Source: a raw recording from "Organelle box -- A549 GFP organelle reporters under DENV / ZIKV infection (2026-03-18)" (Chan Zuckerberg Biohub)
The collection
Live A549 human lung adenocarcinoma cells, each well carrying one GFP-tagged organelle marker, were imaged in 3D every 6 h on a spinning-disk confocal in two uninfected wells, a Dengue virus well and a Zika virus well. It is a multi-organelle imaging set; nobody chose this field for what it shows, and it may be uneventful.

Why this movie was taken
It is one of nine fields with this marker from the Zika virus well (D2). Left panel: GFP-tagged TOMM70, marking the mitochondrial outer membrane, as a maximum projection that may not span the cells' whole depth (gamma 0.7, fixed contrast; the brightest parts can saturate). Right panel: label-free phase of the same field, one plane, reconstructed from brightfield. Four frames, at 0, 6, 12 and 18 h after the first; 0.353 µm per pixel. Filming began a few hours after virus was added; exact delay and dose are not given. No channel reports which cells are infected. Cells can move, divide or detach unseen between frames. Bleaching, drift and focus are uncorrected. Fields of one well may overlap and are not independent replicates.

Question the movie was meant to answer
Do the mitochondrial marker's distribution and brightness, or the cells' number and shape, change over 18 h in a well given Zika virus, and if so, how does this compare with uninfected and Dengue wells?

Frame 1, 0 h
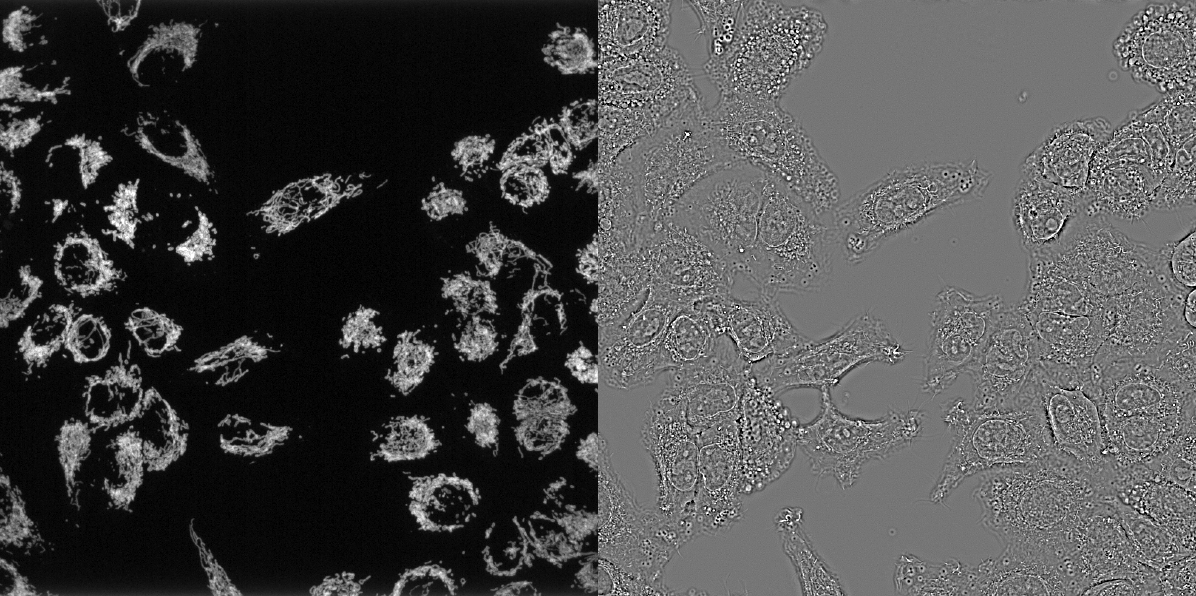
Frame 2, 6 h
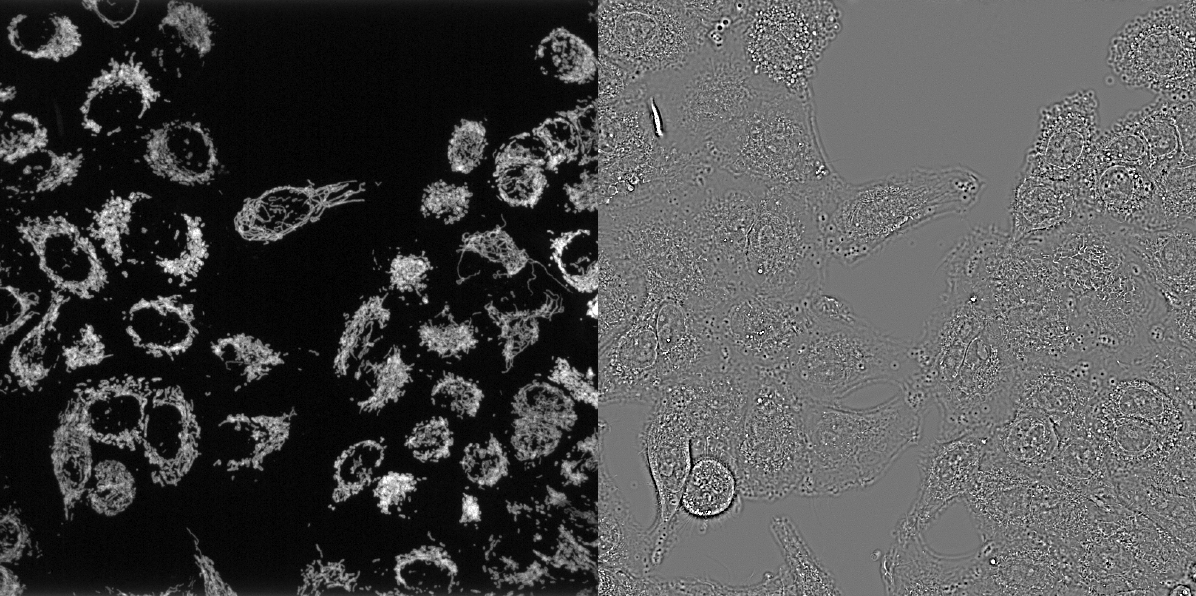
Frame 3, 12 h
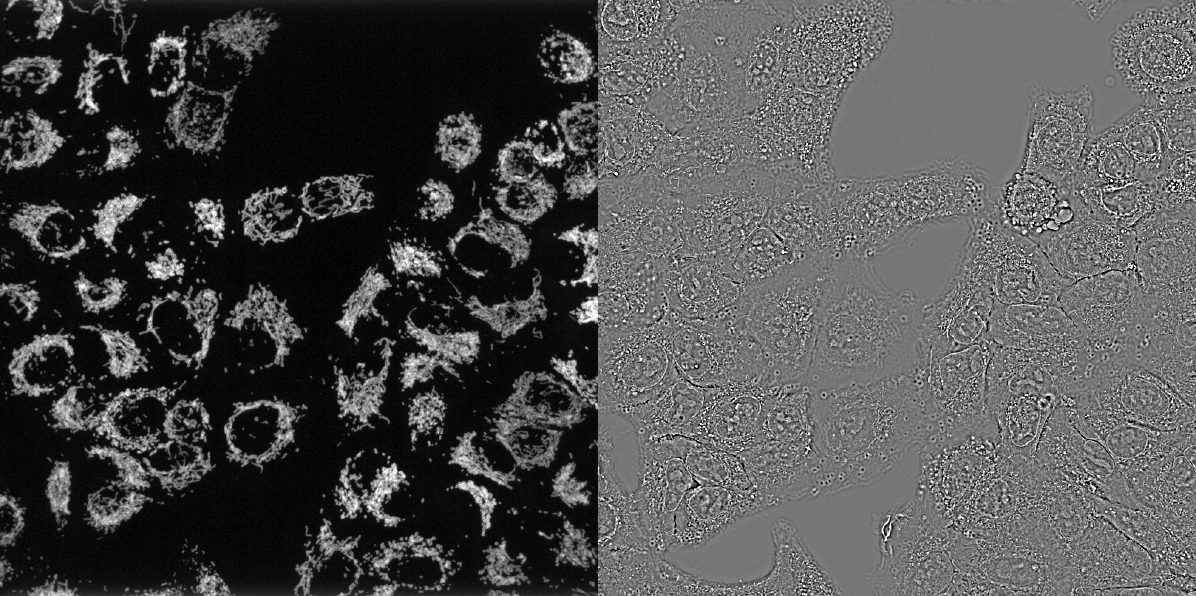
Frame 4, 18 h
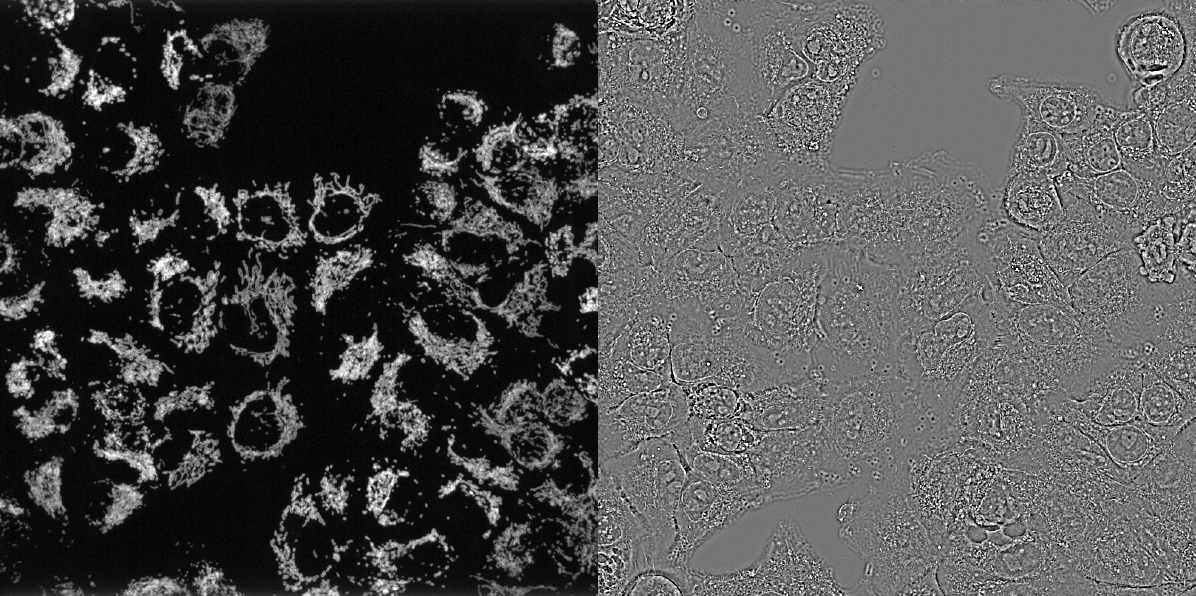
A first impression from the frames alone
Short, detached mitochondria accumulate over 18 h at steady TOMM70 brightness. Frames show dense perinuclear clusters gaining halos of short TOMM70 pieces in periphery that was nearly empty at 0 h. The earlier measurements in the notes put the rise at about twofold relative to mitochondrial area here and 1.6-fold in a second Zika field, against 1.1- to 1.5-fold in uninfected fields and none in the one Dengue field. Steady brightness argues against simple loss of the outer-membrane marker. Inference: the balance may shift mildly toward fission, possibly in infected cells. This field already had many round small pieces at 0 h, there is one Zika well, and crowding or focus could contribute.

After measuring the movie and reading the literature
Mitochondria look slightly more broken up in Zika well
Over 18 hours in three fields of one Zika-virus well, the mitochondria of lung-derived cells shifted modestly toward more separate pieces, more than in three uninfected fields and one dengue field, but with one Zika well and no marker of infection the virus cannot be shown to be the cause.

What cannot be tested comes first. There is one Zika well, no channel marks infected cells, and the images are maximum projections. Cause and mechanism therefore stay open.

What is seen is a modest change in mitochondrial layout. In the main field, isolated pieces rose from 94 to 244, or 12.0 to 22.9 per 10,000 pixels of mitochondrial area; a locally adaptive count rose 1.65-fold, at steady marker brightness. It held at three thresholds, and blurring lowers rather than raises the index. Part of the halo seen by eye is simply more cells and area, which grew 36%. The word 'short' is less secure: the typical isolated piece hardly changed length and was no rounder in the main field. More pieces are detached, rather than each becoming smaller.

The same direction appears in 3 of 3 Zika fields opened. Two uninfected fields rose less (1.27- and 1.12-fold) and the one dengue field did not. Zika and uninfected patches began equal and separated by 18 h (0.141 versus 0.122). With the field as the unit, the split in mean slopes was the most extreme of 35 arrangements. Adjusting for density, brightness, packing and contrast left it unchanged, so crowding or cell flattening under projection is not a sufficient account as far as 2D proxies can tell.

Several results pull the other way. With medians, the main field's slope is below that of one uninfected field. Its share of highly fragmented patches at 18 h (12/58) matches an uninfected field (13/58). Density-matched gaps were significant only in the densest class. A first blinded sheet found no difference (9/18 each); a second found 17/30 against 6/30. Sharpness rose slightly in the two other Zika fields. The shift is small against cell-to-cell spread.

Two readings remain. Zika is reported to fragment mitochondria in neural cells at 24 h (PMC7785723) and, through Drp1, in trophoblasts (PMC10539660), while other cells show elongation. A mild effect in A549 cells would be another case of a known kind. Alternatively, A549 mitochondria change shape with time on the dish without virus (PMC7993880), or this well drifted for another reason. I put virus causation near 50%. Fission is inference, since reduced fusion or stress would look the same.

The record reports no result and has no paper. The decisive test is several wells per virus, fixed at 18 h, comparing virus-positive and virus-negative neighbours in 3D.

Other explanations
1. Time in culture and crowding. For: A549 mitochondria are heterogeneous, and swollen 'mito-bulbs' increase with time on the dish (PMC7993880); uninfected2_7 rises 0.109 to 0.127. Against: group-by-time term unchanged after adjusting for density, brightness and area (0.0085 to 0.0090). Explains part; about 25-30% that it explains most.
2. Well effect unrelated to virus (position, medium, inoculum, stress). For: one Zika well. Against: equal start values argue against a constant offset only, not a stress that develops. About 20%; not excludable.
3. Projection: cells flatten as they spread, so fewer mitochondria overlap in the maximum projection and more pieces separate. For: slight fall in packing and some rise in contrast in Zika fields. Against: adding packing and contrast leaves the term at 0.0089. These are 2D proxies, so depth is not excluded. About 10%.
4. Focus, brightness, saturation or threshold. Against: checks. For: fine-detail power rose in ZIKV_3 (0.120 to 0.131) and ZIKV_8 (0.113 to 0.121), and sharper images raise the index slightly; it was flat in the main field. Under 5% as the main cause.
5. Swelling. For: hollow-looking round pieces by eye. Against: width and centre/rim not consistently changed. Unlikely.

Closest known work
NEAREST: PMC7785723 (opened, passages): Zika-infected neural stem cells and SNB-19 cells at 24 h show fragmented mitochondria, short rods and swollen puncta, with less MFN2. Same: direction and rough timing. Differs: neural cells, MitoTracker, virus stained.
PMC10539660 (opened, passages): Zika in JEG-3 trophoblasts gives round, shortened mitochondria from 4 hpi, Drp1 dependent; NS4A. Its discussion notes elongation with Zika in umbilical cord mesenchymal cells and a fusion benefit for dengue. Differs: cell type, mechanism tested.
PMC13106158 (opened, passages): Zika in HTR-8 trophoblasts lowers fusion and fission transcripts. Differs: transcripts and EM.
PMC7993880 (opened, passages): uninfected A549 cells have heterogeneous, often swollen mitochondria, more with time on the dish. No virus; the main rival.
PMC7534337 and PMC12713146: openings only, not opened.
WHAT IS LEFT AS NEW, if the virus is the cause: a mild version in live A549 cells, followed over time with an outer-membrane marker. Eight searches found no such paper; not proof of absence.

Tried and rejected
Structure-tensor coherence falls in Zika fields (0.427 to 0.404; 0.422 to 0.384; 0.424 to 0.403) but also in one extra control (0.434 to 0.415). Hole counts, centre/rim ratio, half-maximum diameter and thickness gave no consistent swelling. Isolated-piece length did not fall in ZIKV_3 or ZIKV_8. Blinded sheet 1 was null, with my total of 18 partly forced; sheet 2, unforced, separated the groups. A field-overlap check was uninformative: the known same-field pair gave a lower peak (z 4.8) than different fields (z 6.7-7.2). view_frames could not open other9.

